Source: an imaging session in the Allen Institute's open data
# One picture, many codes: eye position shifts which cells answer in primary visual cortex

A mouse with its head fixed in place still moves its eye, and this one did so about 500 times in an hour. The jumps were typically only about six degrees wide. Yet a large one could hand the picture on the screen from one set of cortical neurons to a mostly different set. In this patch of primary visual cortex, eye position explained about four times as much of a cell's flash-to-flash variation as running did. Half an hour of elapsed time changed the pattern of active cells far less than a single eye movement.

The mouse also ran in fits and starts, took long rests, and largely gave up its task after twenty minutes. The same cells can therefore be followed through several states. They were quietest in the first seconds after a stop, and in long rests they fell into a rhythm of three to four beats a second.

## The circuit and the experiment

The cells are excitatory neurons 175 micrometres deep, in layer 2/3 of primary visual cortex. Neurons in this layer receive visual input largely by way of layer 4 and pass their output to deeper layers and higher visual areas. Each responds to features within a small region of the retinal image, its receptive field. Local inhibitory neurons, which were not recorded, regulate how readily they fire.

In a five-month-old male mouse, 459 of these cells were imaged 31 times a second using the slow calcium indicator GCaMP6s. “Activity” below means rises in a cell's calcium signal, after removing the glow of the surrounding axons and dendrites, the neuropil. It probably reflects bursts better than single spikes.

For an hour, one of eight photographs flashed for a quarter of a second, with half a second of grey between flashes. The picture repeated until it changed, and licking after a change earned water. There were 4,644 flashes, 295 changes and 158 omitted flashes. This was the mouse's second set of pictures, but it had seen them in seven earlier sessions, so they were hardly new. Five minutes of grey came before and after the task, followed by ten showings of a 30-second film.

As is usual in this layer, the code was sparse. Of the 459 cells, 315 (69%) responded to some picture more than chance allows, and 107 met a stricter standard as consistent responders, dependably more active in the flash than in the grey just before it. Only eight cells were detectably active in a typical flash, against four in an equal stretch of grey. Even so, while the mouse ran, the pattern identified the picture on 97% of held-out flashes.

All measurements come from this one session. Ranges in brackets are 95% confidence intervals. Eye angles are estimated from the eye's apparent size, so their scale is rough and the true angles may be larger.

## Eye position selects the responding cells

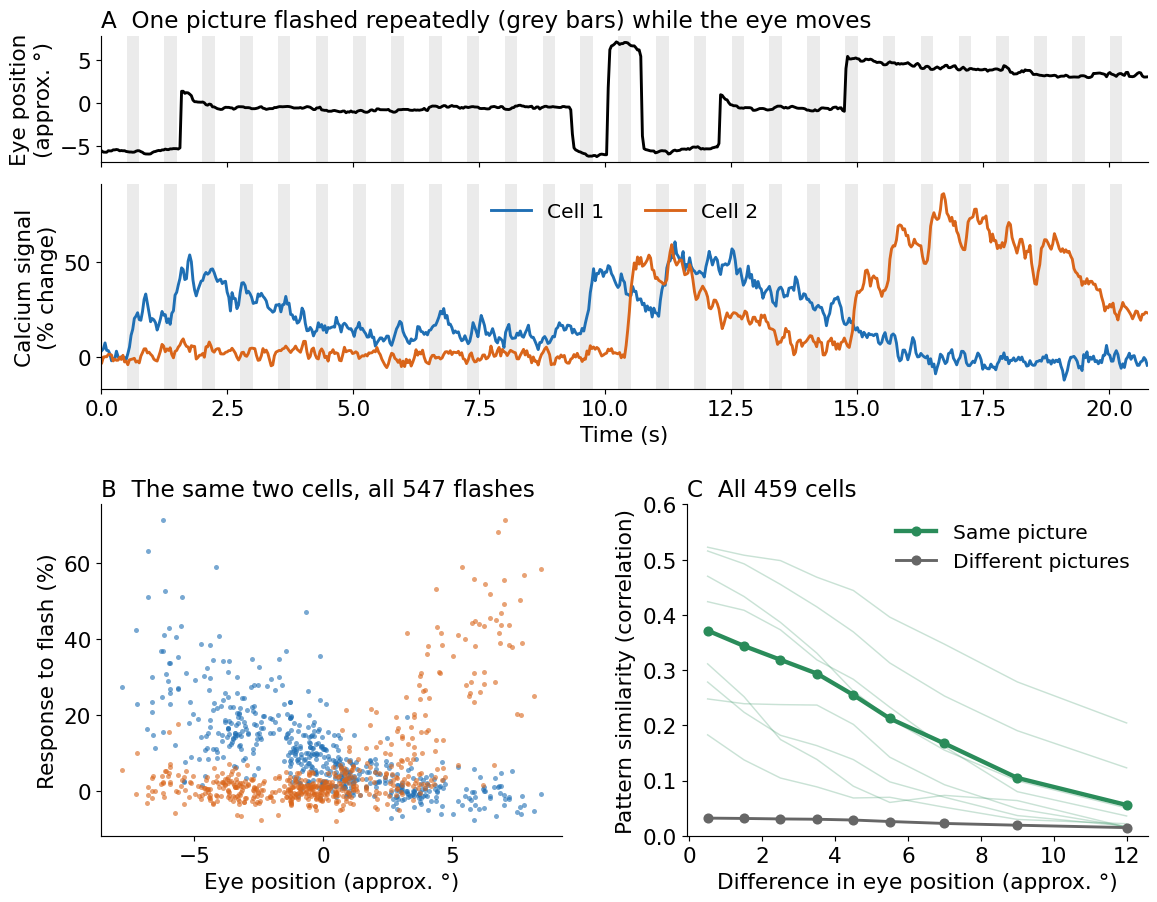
The two cells in panels A and B prefer the same photograph but seldom answer it together. One responds when the eye points to one side, the other when it points to the opposite side. They are especially clear examples of a common property. Horizontal eye position shaped the responses of 191 of the 315 picture-responsive cells (61%). On held-out flashes of their best picture, these cells fired 31% of the time with the eye in their favoured position and 5% of the time with it at the far side of its range.

Averaged across all responsive cells, eye position uniquely predicted 7.7% of the variation in response to the best picture. Running predicted 1.8%, pupil size 0.1% and time in the session nothing. Among the consistent responders, the eye's share was 16%. Most variation remained unexplained.

The population pattern changed steadily as the eye moved, for all eight pictures (panel C, where faint lines are single pictures). During running, two flashes of one picture gave patterns that correlated at 0.37 if the eye was within a degree of the same place. With positions more than 8° apart, the correlation was 0.09, close to the 0.03 for different pictures. Time mattered much less. With the eye matched, flashes over 30 minutes apart correlated at 0.36, against 0.39 for flashes under five minutes apart. The film gave an independent confirmation: the same moment evoked patterns correlating at 0.45 with the eye matched and 0.13 with it more than 5° away.

This limits what a downstream neuron could read. A classifier trained with the eye on one side named the picture 98% of the time on that side, but only 38–51% of the time on the other, about 9° away. Chance is one in eight. Trained across all positions, it scored at least 96% on both sides. The information is always present, but different cells carry it.

The likely mechanism is simple: moving the eye slides a different part of the photograph into each receptive field. A signal about eye posture, or a mechanical artefact, should favour the same side whatever the picture. Instead, a cell's side preference repeated well for its best picture (correlation 0.90) and said nothing about its second-best picture (−0.07). Allowing for brain movement barely altered the effect. Side preferences did weakly resemble those on the grey screen (about 0.2), so a small postural contribution remains possible.

Eye position also made cells look like partners or rivals. Pairs that preferred the same picture but fluctuated in opposition had a mean correlation of −0.18, which became +0.03 once the eye was accounted for. The most tightly coupled pairs fell from 0.52 to 0.33. The average over all such pairs did not fall, so the eye explains who fires with whom better than it explains shared fluctuation in general.

## An eye jump refreshes the response to a repeated picture

The eye's rapid jumps, or saccades, had a median size of about 6°. During running, the first flash after a saccade drew 1.48 times the activity of flashes seen with a settled eye (1.31–1.67). The effect held in the middle of established runs and at matched eye positions. Over the whole hour, a real change of picture gave a similar boost, 1.52 times the activity of a repeat (1.35–1.70). The two were equal only after the mouse gave up, however. In the first 20 minutes, a change drew 1.29 times the activity of a flash after a saccade (1.10–1.50), with a sharper early peak.

The mouse seldom confused the two events. During those 20 minutes it licked after 70% of real changes. It licked after 8 of 57 repeats that followed a sizeable eye shift (14%), not reliably more than the 9% after repeats with a steady eye. Shifts of more than 6° may occasionally have fooled it, drawing licks on 8 of 39 occasions. A moderate surge of fresh activity in this patch was therefore usually not enough to make the animal report a change.

Both surges probably arise in part because the image reaches cells and synapses that have not just been used. A non-visual contribution is also possible. On the grey screen, the cells' activity rose about fourfold after the six saccades made before the task, though not after the nearly 40 made afterwards. Other work shows that the pulvinar, a thalamic nucleus, sends visual cortex a non-visual signal during saccades (Miura and Scanziani, 2022). Such a signal might let the brain discount changes of its own making. This session cannot test that.

## The layer is quietest just after the mouse stops

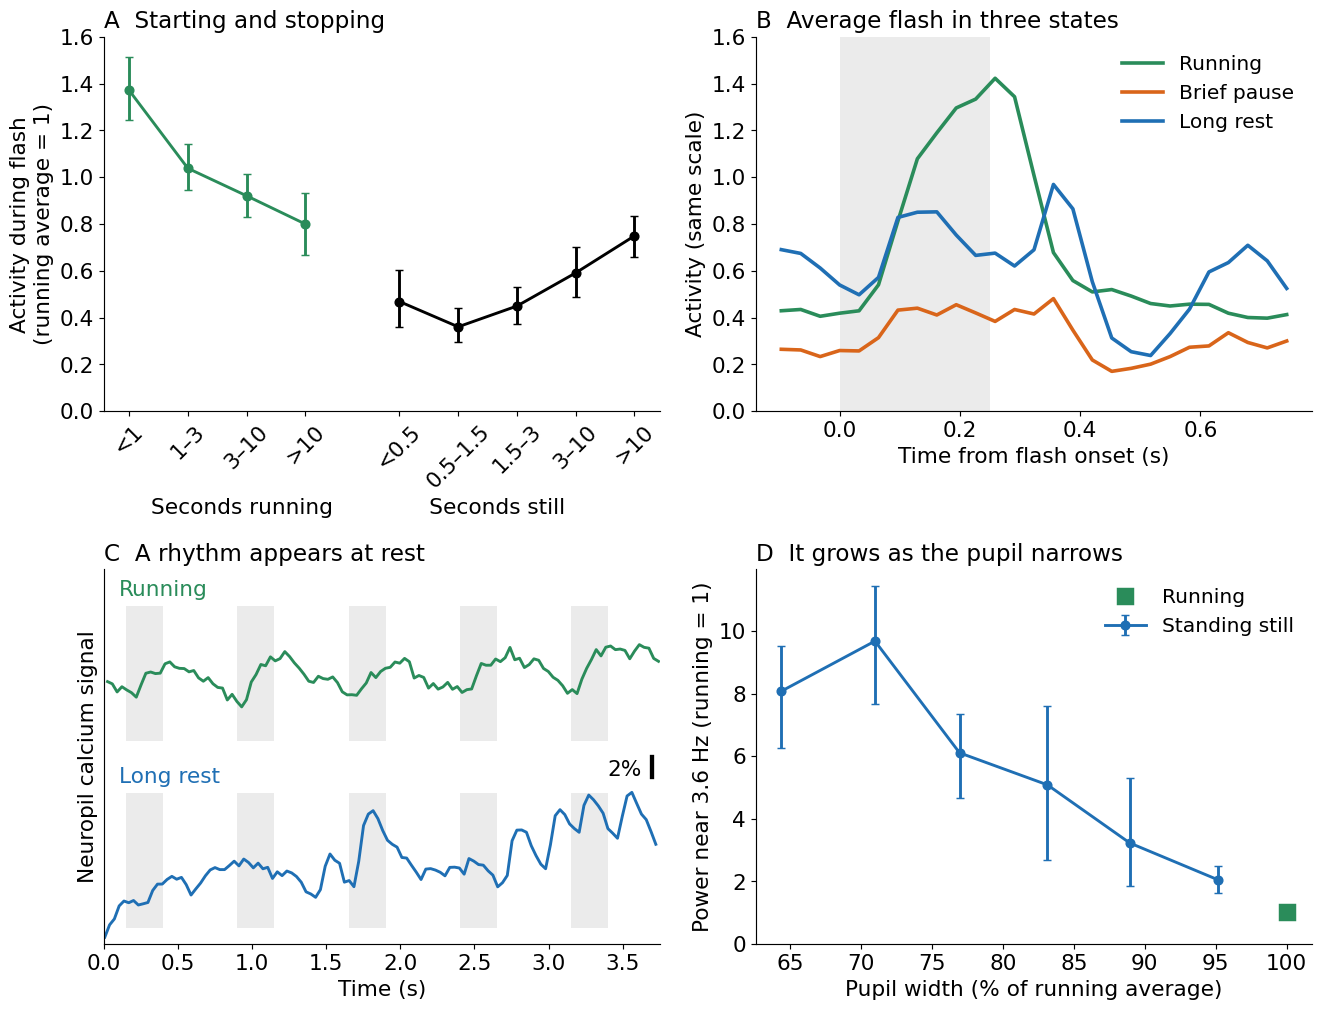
The mouse ran for half of the task, in bouts broken by some 245 brief pauses. From half a second to three seconds after a stop, flashes drew only 41% of the activity they drew during running (35–48%; panels A and B). The drop appeared within the first half second and affected 91 of the 107 consistent responders. Picture identification fell from 97% to 78%. Licking, saccades and eye position did not account for the loss, and it was at least as large when pupil size was matched.

Starting had the opposite effect. Activity in the first second of a run was 1.37 times the running average, or 1.18 times without saccades, and it sagged as the run went on.

After more than ten seconds of stillness, activity stood at 75% of the running level, even though the pupil was then at its narrowest. What returned was mostly background activity, which rose between flashes too. Counting only the rise above that background, responsive cells gave 38% of their running response in pauses and 39% in rests, and the picture was no easier to identify in rests than in pauses. The rests were 13 episodes, concentrated in the twelve minutes after the mouse gave up, and they may be a different state from the outset, not just pauses that lasted longer.

Running did not simply excite the cells. On the grey screen after the task, about as many were more active during stillness as during running (157 against 164). Total activity there was actually higher in stillness, with three cells supplying half the difference.

Running is known to act on this layer's inhibitory and excitatory cells in ways that depend on visual input (Pakan and colleagues, 2016). Here it behaves like an amplifier of that input. One guess for the overshoot at the start of a run is that amplification switches on within a second, while a slower adaptation works against it. The dip after a stop would be an interval in which the amplification has gone and the background activity of rest has not yet built up.

## In long rests the layer rings at 3.6 Hz

During running, each flash produced one wave of activity. At rest the cells produced three, about 0.15, 0.35 and 0.7 seconds after flash onset (panel B above). The neuropil showed bouts of oscillation peaking at 3.6 Hz (panel C shows a strong one). Power around that frequency was ten times higher in long rests than in running, and it generally grew as the pupil narrowed (panel D).

Cell bodies took part: their summed activity had a coherence of 0.58 with the neuropil rhythm, on a scale from zero to one. Sideways brain movement had a coherence below 0.01. The rhythm was also more than a fixed echo of the flashes, since its peak remained after the average flash response was removed. Whether it needs the flashes at all is open, because few were omitted during rests and the mouse never rested long on the grey screen.

Electrical recordings describe a 3–6 Hz rhythm in mouse visual cortex that resembles the primate alpha rhythm (Senzai and colleagues, 2019), and familiar stimuli can trigger oscillations near 5 Hz (Gao and colleagues, 2021). This is plausibly a member of that family. The onset and offset of each flash are a quarter of a second apart, close to one cycle, so they may push a resting circuit near its natural frequency. Whether the pacemaker lies in cortex or thalamus is unknown here. The rhythm was much weaker in brief pauses than in rests, so it is a poor explanation for the dip after stopping.

## The change response fades while the picture stays legible

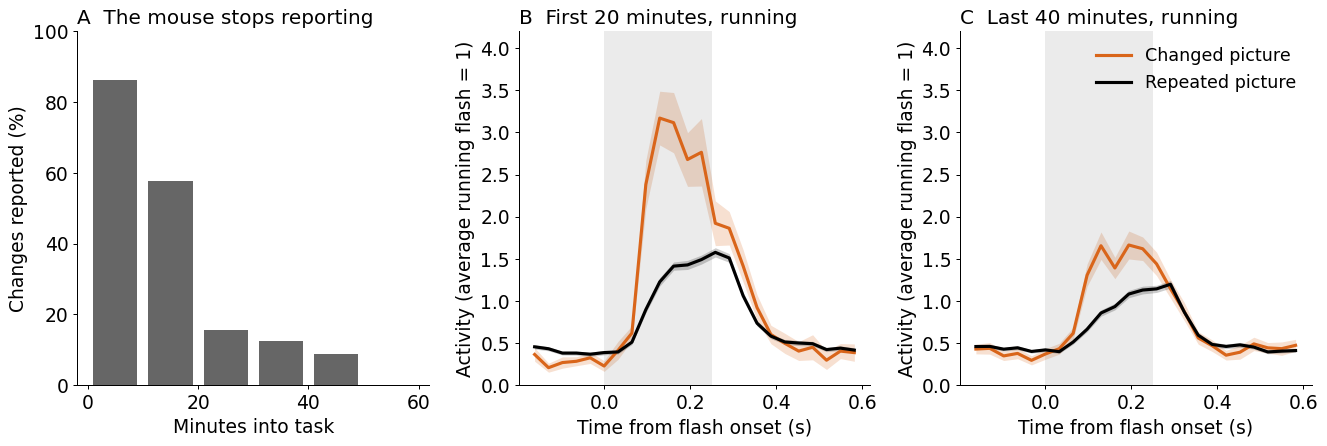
The mouse reported 57 of 81 changes in the first 20 minutes and only 19 of 214 afterwards. It did not simply grow drowsy. When it ran through changes late in the session, it ran at least as fast as before, about 37 cm per second, and its pupil was 9% wider.

Comparing running with running, activity evoked by changes fell by 40% (21–54%) between the two periods. Activity evoked by repeats fell by 23% (13–32%). A change drew 1.73 times the activity of a repeat early on and 1.35 times later, although the evidence that this ratio itself shrank is borderline.

The extra response was early and brief. Over the whole session, changes drew 2.3 times the repeat activity at 130 milliseconds but only 1.1 times at 290 milliseconds. The median lick came at 470 milliseconds. After missed changes, the second flash of the new picture was already back at the repeat level. This time course fits fast adaptation of the input, which one flash is enough to establish.

The size of the response did not consistently predict the decision. Allowing for picture, running and time, reported changes drew 0.97 times the activity of missed ones (0.77–1.22). The ratio was 0.79 in the first 20 minutes (0.53–1.29), while the 19 late reports tended to follow larger responses, about 1.4 times those of misses (1.0–1.9). Of 92 late changes that the running mouse ignored, the cells correctly identified the new picture on 86. The picture was thus still available to later areas, and the failure to respond may have arisen there, perhaps because the mouse was no longer thirsty.

Lost motivation and an hour of habituation cannot be separated as causes of the fading. A failing indicator is unlikely, because the cells kept their resting brightness and later responded vigorously to the film. One response escaped the fading: the flash after an omission was no stronger than a repeat early on, but 1.65 times as strong as the weakened repeats later (1.36–1.98).

## Cells keep their place in time, and some fill the gaps

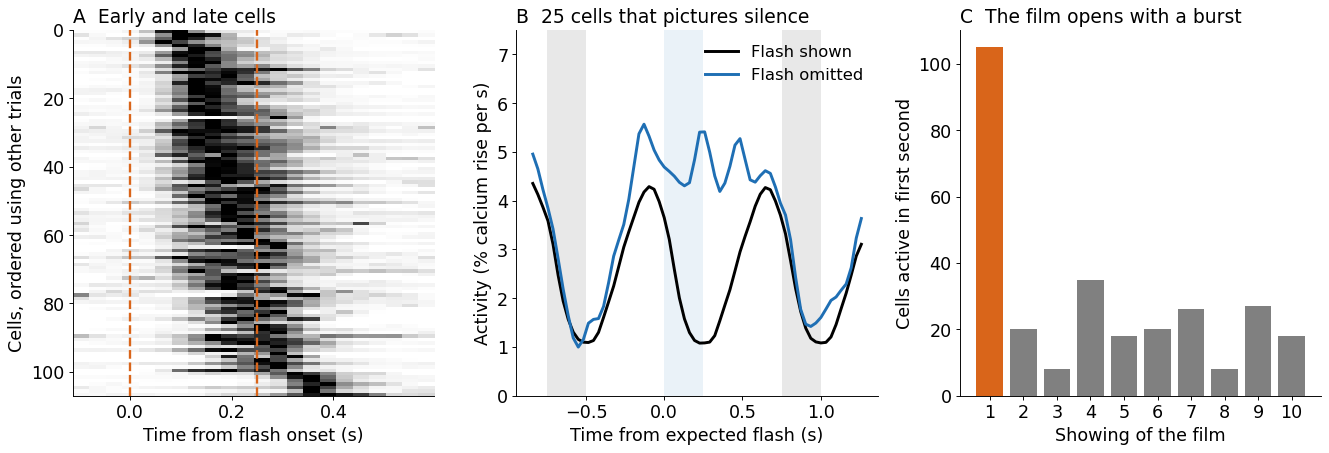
The population began responding 65–100 milliseconds after flash onset. Among the 107 consistent responders, the midpoint of the response had a median of 212 milliseconds, and eight in ten fell between 160 and 276 milliseconds (panel A, where dashed lines mark the flash). Each cell kept its place, with timing correlating at 0.88 between separate halves of the trials. Eight cells had midpoints later than 300 milliseconds, after the picture had gone, and may be responding to its disappearance. The order could reflect fast feedforward input followed by slower local recruitment, though the indicator adds delays of its own.

Another 25 cells, 5% of the population, ran in the opposite phase (panel B). Each flash cut their activity by about 70%, and they resumed in the grey interval, where they supplied 38% of all activity. All eight pictures suppressed the group. These cells stayed active through the long grey periods and were quieter during the film.

Because their activity climbs before each flash, they might seem to anticipate it. Omissions argue against this. When the flash failed to come, the group simply carried on at the same level until the next one silenced it. At most one cell in the whole population showed a dependable additional rise during omissions. That differs from the VIP class of inhibitory neurons, whose activity ramps up through omissions of familiar pictures (Garrett and colleagues, 2020). The simplest account is that these excitatory cells have a standing drive, which pictures interrupt by recruiting broadly tuned inhibition.

## The film wakes cells that the pictures left silent

The film drove 249 cells repeatably, including 73 with no detectable excitatory response to the photographs. Its first second, arriving after five minutes of grey, activated 105 cells (panel C above). The same second activated only 8 to 35 cells in the nine later showings, and the first second of the picture task had activated 28. Recovery from adaptation during the grey, together with surprise at a moving scene, is a reasonable explanation. It was a single event, however, and a saccade just preceded it. Nor do such bursts need a film: one as large came as the opening grey period began, and a few during the task reached about 90 cells.

Only 57 cells (12%) showed no dependable response to anything: neither excitation by pictures or film nor suppression by flashes. They were nearly as bright as the others and all produced occasional calcium events, but at about a quarter of the usual rate, 0.6 against 2.1 per minute. They may be less excitable, or tuned to features that never appeared. Given how sharply their neighbours depended on eye position, some may have needed only one of these same photographs, shifted a few degrees further.

